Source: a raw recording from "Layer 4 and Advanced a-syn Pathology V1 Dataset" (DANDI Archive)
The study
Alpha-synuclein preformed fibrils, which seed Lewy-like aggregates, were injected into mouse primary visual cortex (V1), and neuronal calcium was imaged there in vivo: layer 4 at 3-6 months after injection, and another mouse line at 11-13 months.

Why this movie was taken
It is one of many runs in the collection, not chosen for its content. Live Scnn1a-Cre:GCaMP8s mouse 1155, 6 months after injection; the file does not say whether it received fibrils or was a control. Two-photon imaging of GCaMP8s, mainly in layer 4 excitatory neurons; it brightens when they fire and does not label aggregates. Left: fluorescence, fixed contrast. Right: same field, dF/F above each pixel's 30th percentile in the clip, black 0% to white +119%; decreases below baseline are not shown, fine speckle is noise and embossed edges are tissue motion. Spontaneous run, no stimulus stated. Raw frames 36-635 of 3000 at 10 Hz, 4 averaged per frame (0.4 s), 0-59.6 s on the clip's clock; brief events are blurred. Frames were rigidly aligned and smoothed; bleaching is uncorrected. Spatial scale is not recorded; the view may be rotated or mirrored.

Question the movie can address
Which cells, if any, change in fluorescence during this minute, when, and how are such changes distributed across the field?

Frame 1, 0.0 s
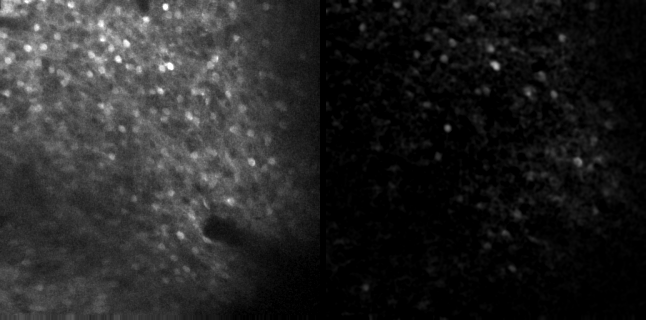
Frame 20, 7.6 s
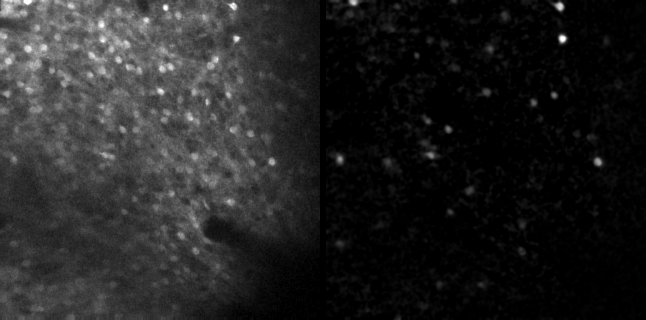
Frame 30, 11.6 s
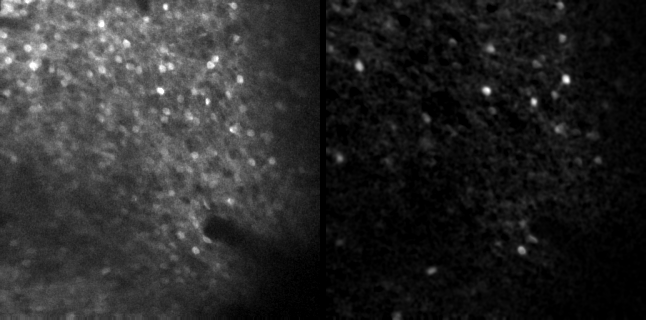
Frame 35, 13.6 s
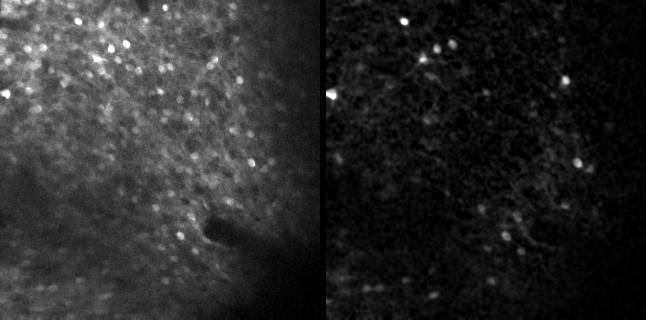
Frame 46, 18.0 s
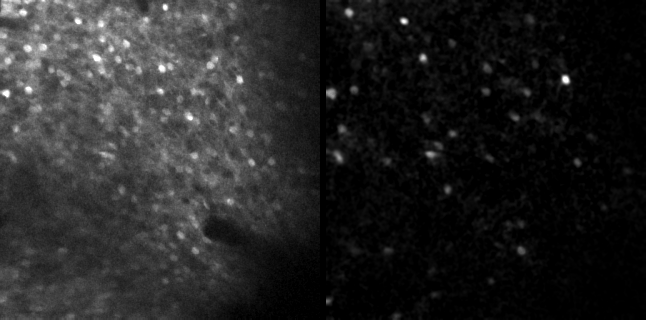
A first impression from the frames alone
Immediately adjacent cells swap between the ends and the middle of the minute, with offsets in different directions. Seen: the cell leading at 0 s is raised at 0-8 s and again at 50-60 s, while in mid-minute a different profile about one soma away appears there (for example 16.8, 27.2 and 32.0 s). The cell that flares at 3.2-4.8 s shows at 0-8 s and 50.8 s, while a neighbour about a soma away shows at 18-20, 28, 44 and 47.6 s. The cell active from 52.4 s sits beside one active at 25-49 s. The displacement from one partner to the other points in a different direction in each place, so one sideways shift of the tissue cannot explain all three. Inference: the partners probably lie at different depths, and the focal plane occupied one level at the two ends and another in the middle. If so, much of the apparent population turnover and recurrence is depth sampling. A slow change of network state that picks opposite members of each pair is the more exciting but less economical reading.

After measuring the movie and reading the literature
Neighbouring neurons simply fire at different times
Three pairs of adjacent nerve cells in mouse visual cortex do brighten at different parts of the minute, but the cells switch at separate times and such pairs are no commoner than chance, so independent activity fits better than a change of focus, although focus was not measured directly.

No z-stack, structural channel, spike recording or behaviour exists here, so depth and cause are inferred.

What is seen: all three pairs are real cells that alternate broadly as described. At the first site one soma is bright at the start, fades and jumps again at 50 s, while its neighbour 8 px away is active at 14-19 and 25-38 s. At the second, one cell flares at 2-6 s and blips near 50.5 s; a dim neighbour fires at 17-20, 28 and 41-48 s. At the third, one cell turns on at 25 s and fades by 52 s as its neighbour takes over. One part fails: two of the three offsets point nearly the same way.

The depth reading is not supported. One shared focal change should switch partners and bystanders together. Instead, at 8-14.8 s the second site's middle partner has already left its end level (16/16 frames) while the other two have not (15/16 and 16/16 inside). All three middle partners reach their end level within the 14.8-47 s window, after unmixing; without unmixing this return is nearly absent (2, 0 and 0 of 81 frames), so that test is method-dependent. At 8 of 8 transitions the field shows no unusual number of changing cells. Quiet tissue is about as alike between ends (0.980) as with the middle (0.978, 0.974), as in other movies, but moderate drift could hide. Some measures lean towards depth: dark holes match slightly better between ends, quiet similarity dips near 32-40 s, and the dim partner at site two is close to background at the ends.

Opposite neighbours are not enriched: 6 of 14 adjacent changed pairs, 5.97 expected by permutation, and within chance in all six movies. The count is small. With local background subtraction, four of five other movies have nominally more anticorrelated near pairs than far ones, within the permutation range; this vanishes without subtraction.

Processing could contribute. This is one minute of a 5-minute single-plane run, 0.4 s averaging blurs events, the 30th-percentile baseline hides decreases on the right panel, and clipping flattens one cell's late plateau. The epochs were chosen after viewing. None of these creates the separate somata or the traces from the left panel, but excerpting and epoch choice can create the ends-versus-middle grouping.

One residue remains: across cells the two ends resemble each other (r 0.31-0.35), in one movie of six. The joint rise near 50 s is not exceptional (23 cells; typical 24).

Weakly coupled, intermixed excitatory cells in mouse V1 are already described (PMC6557841), and somata tolerate small axial shifts better than boutons (PMC7318612). The record reports no such pairs. I conclude ordinary activity, claimed only for these three pairs.

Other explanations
1. Focal plane at one depth at the ends and another in the middle: about 8% as main cause. Against: (a)-(c) above. Quiet-tissue r is ends 0.980, start-middle 0.978, end-middle 0.974, a spread also seen in the five other movies; vessel profile position unchanged and texture contrast 0.152-0.157. Sensitivity: simulated local contrast change of SD 0.2 gives r 0.979, SD 0.3 gives 0.961, so a moderate change of SD up to about 0.2 would be hidden. For: quiet similarity to 0-8 s dips to 0.967-0.970 near 32-40 s and partly recovers; dark-hole maps are more alike between ends (0.937) than with the middle (0.907, 0.898); interleaved recurrence in quiet cells r 0.41-0.43, 0.12-0.49 by halves, confounded by slow drift; S2B nearly invisible at the ends. A small drift contributing to amplitudes is not excluded.
2. Lateral shift: under 1%. Residual shifts at most 0.5 px against offsets 7.5-8.5 px.
3. Slow network state choosing opposite neighbours: about 5%. For: ends resemblance; S1A, S2A and S3A rise within about 1.2 s near 50 s. Against: 23 of 244 cells rise at 49.2-51.2 s, where a typical 2 s window has 24 (12-41); no excess of opposite adjacent pairs.
4. Bleed-through or display: traces persist after unmixing; clipping explains only S1A's flat top.

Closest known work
Nearest: PMC6557841 (opened, passages). Spontaneous activity of excitatory cells in mouse V1: generally weak pair correlations (mean 0.14), soloists to choristers, no apparent fine-scale clustering, salt-and-pepper topology; correlation falls with distance. Same: adjacent cells are usually only weakly coupled. Differs: superficial layers, GCaMP6s, no end/middle epochs. Left as new: nothing beyond these three examples in a layer 4 line.
PMC7318612 (opened, passages): axial motion of several microns in awake mice; somata of about 10 microns change relatively little, unlike boutons. Same artefact as the reader proposes; differs in imaging boutons with a reference stack.
PMC8643497 (opened, passages): fibril-seeded mice, layer 2/3 of S1, raised spontaneous activity, pair correlations unchanged when stationary. Differs: region, layer, seeding site, no adjacent swapping.
PMC8376248, PMC4974656 (abstracts only): leads only.

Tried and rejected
Residual lateral registration: at most 0.5 px. Quiet-pixel and dark-hole epoch similarity: small differences, partly in favour of depth, not decisive. Recurrence of quiet cells: depends on the middle half used. Circular-shift null for the ends resemblance: invalid, wrapping joins the ends. Near/far anticorrelation with local background: direction depends on the subtraction. Return test without unmixing: came out against. Exponential fits for S3A, S3B and the first S1A decay overlap further events. The 53.2-54 s S3A line in a check matched another detected cell 8 px away. The near-joint rise at 50 s as a population event: not above typical.

